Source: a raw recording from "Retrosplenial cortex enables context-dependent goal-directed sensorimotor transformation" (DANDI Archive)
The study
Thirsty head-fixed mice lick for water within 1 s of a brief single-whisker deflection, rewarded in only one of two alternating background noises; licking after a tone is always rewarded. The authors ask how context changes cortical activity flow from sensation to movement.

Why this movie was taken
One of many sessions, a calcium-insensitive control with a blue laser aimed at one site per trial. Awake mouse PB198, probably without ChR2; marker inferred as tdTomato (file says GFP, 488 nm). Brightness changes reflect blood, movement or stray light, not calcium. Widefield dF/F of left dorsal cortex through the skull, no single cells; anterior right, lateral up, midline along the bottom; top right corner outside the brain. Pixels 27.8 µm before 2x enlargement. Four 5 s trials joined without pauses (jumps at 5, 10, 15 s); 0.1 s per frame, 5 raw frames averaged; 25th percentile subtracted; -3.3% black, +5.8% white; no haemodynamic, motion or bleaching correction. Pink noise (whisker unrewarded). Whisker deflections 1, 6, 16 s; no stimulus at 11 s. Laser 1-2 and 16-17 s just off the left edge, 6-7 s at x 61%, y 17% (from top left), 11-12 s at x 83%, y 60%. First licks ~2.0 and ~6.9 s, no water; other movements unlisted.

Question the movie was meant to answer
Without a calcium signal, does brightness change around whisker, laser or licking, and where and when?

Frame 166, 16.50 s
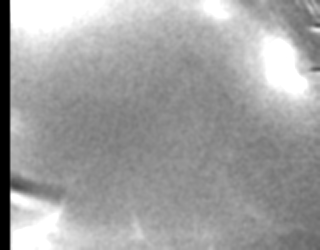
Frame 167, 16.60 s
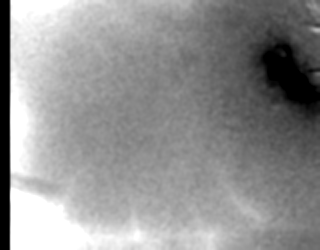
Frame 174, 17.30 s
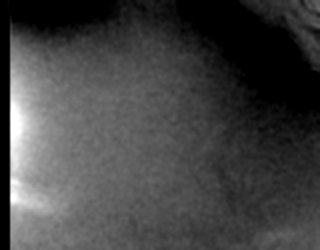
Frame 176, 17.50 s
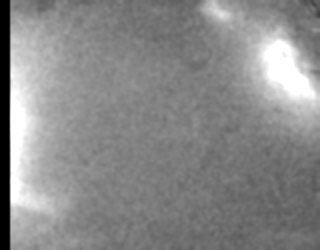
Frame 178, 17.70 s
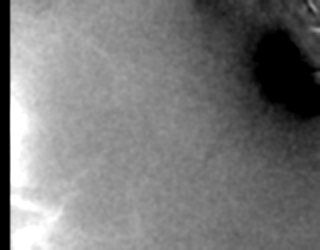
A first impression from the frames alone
Unrewarded touch is followed by the full pre-lick brightness sequence even when no lick is listed. Seen: posteromedial cortex brightens and the posterior streak reverses at 16.4 s. The anterolateral patch turns dark at 16.6 s, and the lateral margin is dark by 16.8-17.0 s. The same order occurs at 1.2-1.7 s and 6.2-6.7 s, about 0.3 s before the listed licks. The jolt starts 0.2, 0.2 and 0.4 s after touch, yet the lateral collapse arrives about 0.6-0.8 s after touch each time. Inference: the unrewarded touch may still launch an orofacial or postural programme that is withheld, or that misses the lick sensor. If so, 'no lick' trials are not movement-free, and a contextual difference in tongue-jaw cortex could partly reflect movement. Every touch here coincided with laser, and there are only three trials. Notes on other sessions say the collapse can follow touch without laser, and that another control mouse was mostly still.

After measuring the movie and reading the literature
A no-lick trial that looks like a lick
In one of seven control trials where a whisker touch was scored as bringing no lick, brightness changed almost exactly as it does around this mouse's real licks but about 0.2 s late; whether the mouse licked late, missed the spout or held back could not be tested.

The test that would settle this finding, the spout sensor trace or face video of the trial, could not be run. What follows separates what is seen from what is guessed.

A mouse about to lick moves its face and often its body, and this can shift the brain or the light reaching the camera. This animal's marker does not report calcium, so sudden brightness changes mainly show movement.

Seen: after the touch at 16 s, scored without a lick, posterior medial cortex brightens at 16.4 s, the anterior lateral patch turns black at 16.6 s and the lateral margin by 16.8 s. Texture outside the brain changes at 16.4 s too. The map correlates 0.91 and 0.94 with this movie's two lick trials, less on pixels that never clip (0.79 and 0.85), and 0.96 with lick trials from another session of the same mouse, an independent template. Movement or stray light is therefore well supported for this event; which part moved is inferred.

The generalisation fails. The full sequence follows 1 of 7 no-lick touches in control mice and 0 of 5 blanks, against 6 of 6 lick trials in other movies, one without laser and one after a tone. The absence is not perfectly clean: smaller look-alikes, about 0.3-0.4 of a lick, follow two no-lick touches and one blank with laser. Nor is the sequence always 'pre-lick': it is 90% complete before the lick in 5 of 8 lick trials, at the lick in 2 and after it in 1.

The likeliest reason is ordinary. Licks follow sequence onset by 0.4-0.8 s. The 16 s event starts 0.2 s later than its neighbours, so it predicts a lick at about 1.05 s, with an error near 0.14 s, and the window closes at 1.0 s. That is compatible with a late lick (45%) but does not prove one. A missed contact (23%), a withheld movement (15%), a chance movement (12%) and laser (4%) remain. Size and duration lie at the low end of, or just below, those of lick trials and do not point to an aborted movement.

The source paper's passages that I read do not report this. It concentrates on the first 120 ms, before this event's 0.4 s onset, so its early results are not challenged by it. Averages over later times could include such trials, but one example gives no rate. The nearest known paper that I opened, PMC12119086, already names licking and masseter movement as strong causes of brain movement; PMC8285666 and PMC13346651 select quiet trials for this reason. What is left as new is a single example: a trial labelled 'no lick' need not be free of movement.

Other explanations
1. Lick attempt inside the window, missing the spout or under the piezo threshold, about 23%. For: near-full size; part of the predicted range is below 1.0 s. Against: nothing direct, untested. 
2. Withheld or aborted programme (first reader), about 15%. For: small look-alikes after some no-lick touches show that graded movement exists. Against: size and duration here are those of a lick, not of an abort; absent at full size in 6 of 6 other no-lick touches; PMC8285666 reports no anticipatory jaw and tongue movement in misses and correct rejections (averages). 
3. Spontaneous movement by chance, about 12%. For: jolts occur without touch (12.4 s in the blank; 7.65 s in rec_16214363). Against: quiet-period rises stayed below half of lick size in four movies; 3 of 230 overlapping windows in rec_16214363 just exceeded it, maximum 0.52. Little quiet time was available (30 overlapping windows in main), so the chance rate is poorly known. 
4. Laser light or startle, about 4%. For: main-movie touches all had laser; a PB198 blank with laser had a jolt 0.2 s after laser onset at 29-31% of lick size. Against: laser at 11 s changed nothing; control-site laser alone gave 0.31 and 0.10 in PB195; the lick pattern occurred without laser. Control-site laser alone was not available in PB198. 
5. Blood or bleaching as the main cause, about 1%: too abrupt, reversible, seen off-brain. A slow blood component is not excluded.

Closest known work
NEAREST: PMC12119086 (passages opened). Same: calcium-independent fluorescence changes with behaviour in mice; states that licking, chewing and masseter-related movements are among the strongest drivers of brain movement. Differs: GFP, locomotion and vision, no lick task. 
PMC8285666 (passages opened), Esmaeili 2021. Same: whisker-to-lick widefield task, tdTomato control, jaw video, 'quiet trials'. Differs: anticipatory movement absent on average in misses and correct rejections; delayed response. 
PMC13346651 (passages opened). Same: contextual whisker task; jaw opens (115 ms) before spout contact (330 ms); analyses restricted to quiet trials. Differs: electrophysiology. 
PMC9518861 (abstract only): motion artefacts in an activity-independent channel. 
LEFT AS NEW: one single-trial example in which a lick-like movement artefact accompanies a 'no-lick' label, and its timing beside the window's edge. The mechanism is not new.

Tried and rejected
My earlier remark that the event is short and so favours a partial movement: withdrawn, since lick trials last 1.1-2.8 s above half-maximum. 
Generalisation to no-lick touches: rejected, 1 of 7. 
Posteromedial brightening alone as a readout: rejected, it also occurs at 12.4 s in the blank. 
Registration: failed in a check (argument error), unstable; interior texture too weak. 
COULD PROCESSING MAKE IT? Clipping inflates map similarity (0.91-0.94 falls to 0.79-0.85 on unclipped pixels) and hides true margin amplitudes, but does not create the event. The main template came from the lick trials of the same movie, so I repeated the match with independent templates. Baseline subtraction is a constant per pixel within the clip and cannot produce a sudden change; the splices are at 15 and 20 s. Five-frame averaging limits timing to 0.1 s (0.15 s in one rec_16214363 figure, which averages 15 raw frames per displayed frame), and hides individual licks. dF/F and display scale differ between movies, so amplitudes are compared only roughly. The clips are excerpts, so the seven no-lick touches are not a random sample. 
Positive control: the projection rose in all 8 lick trials, two of them the template's own, so 6 independent.

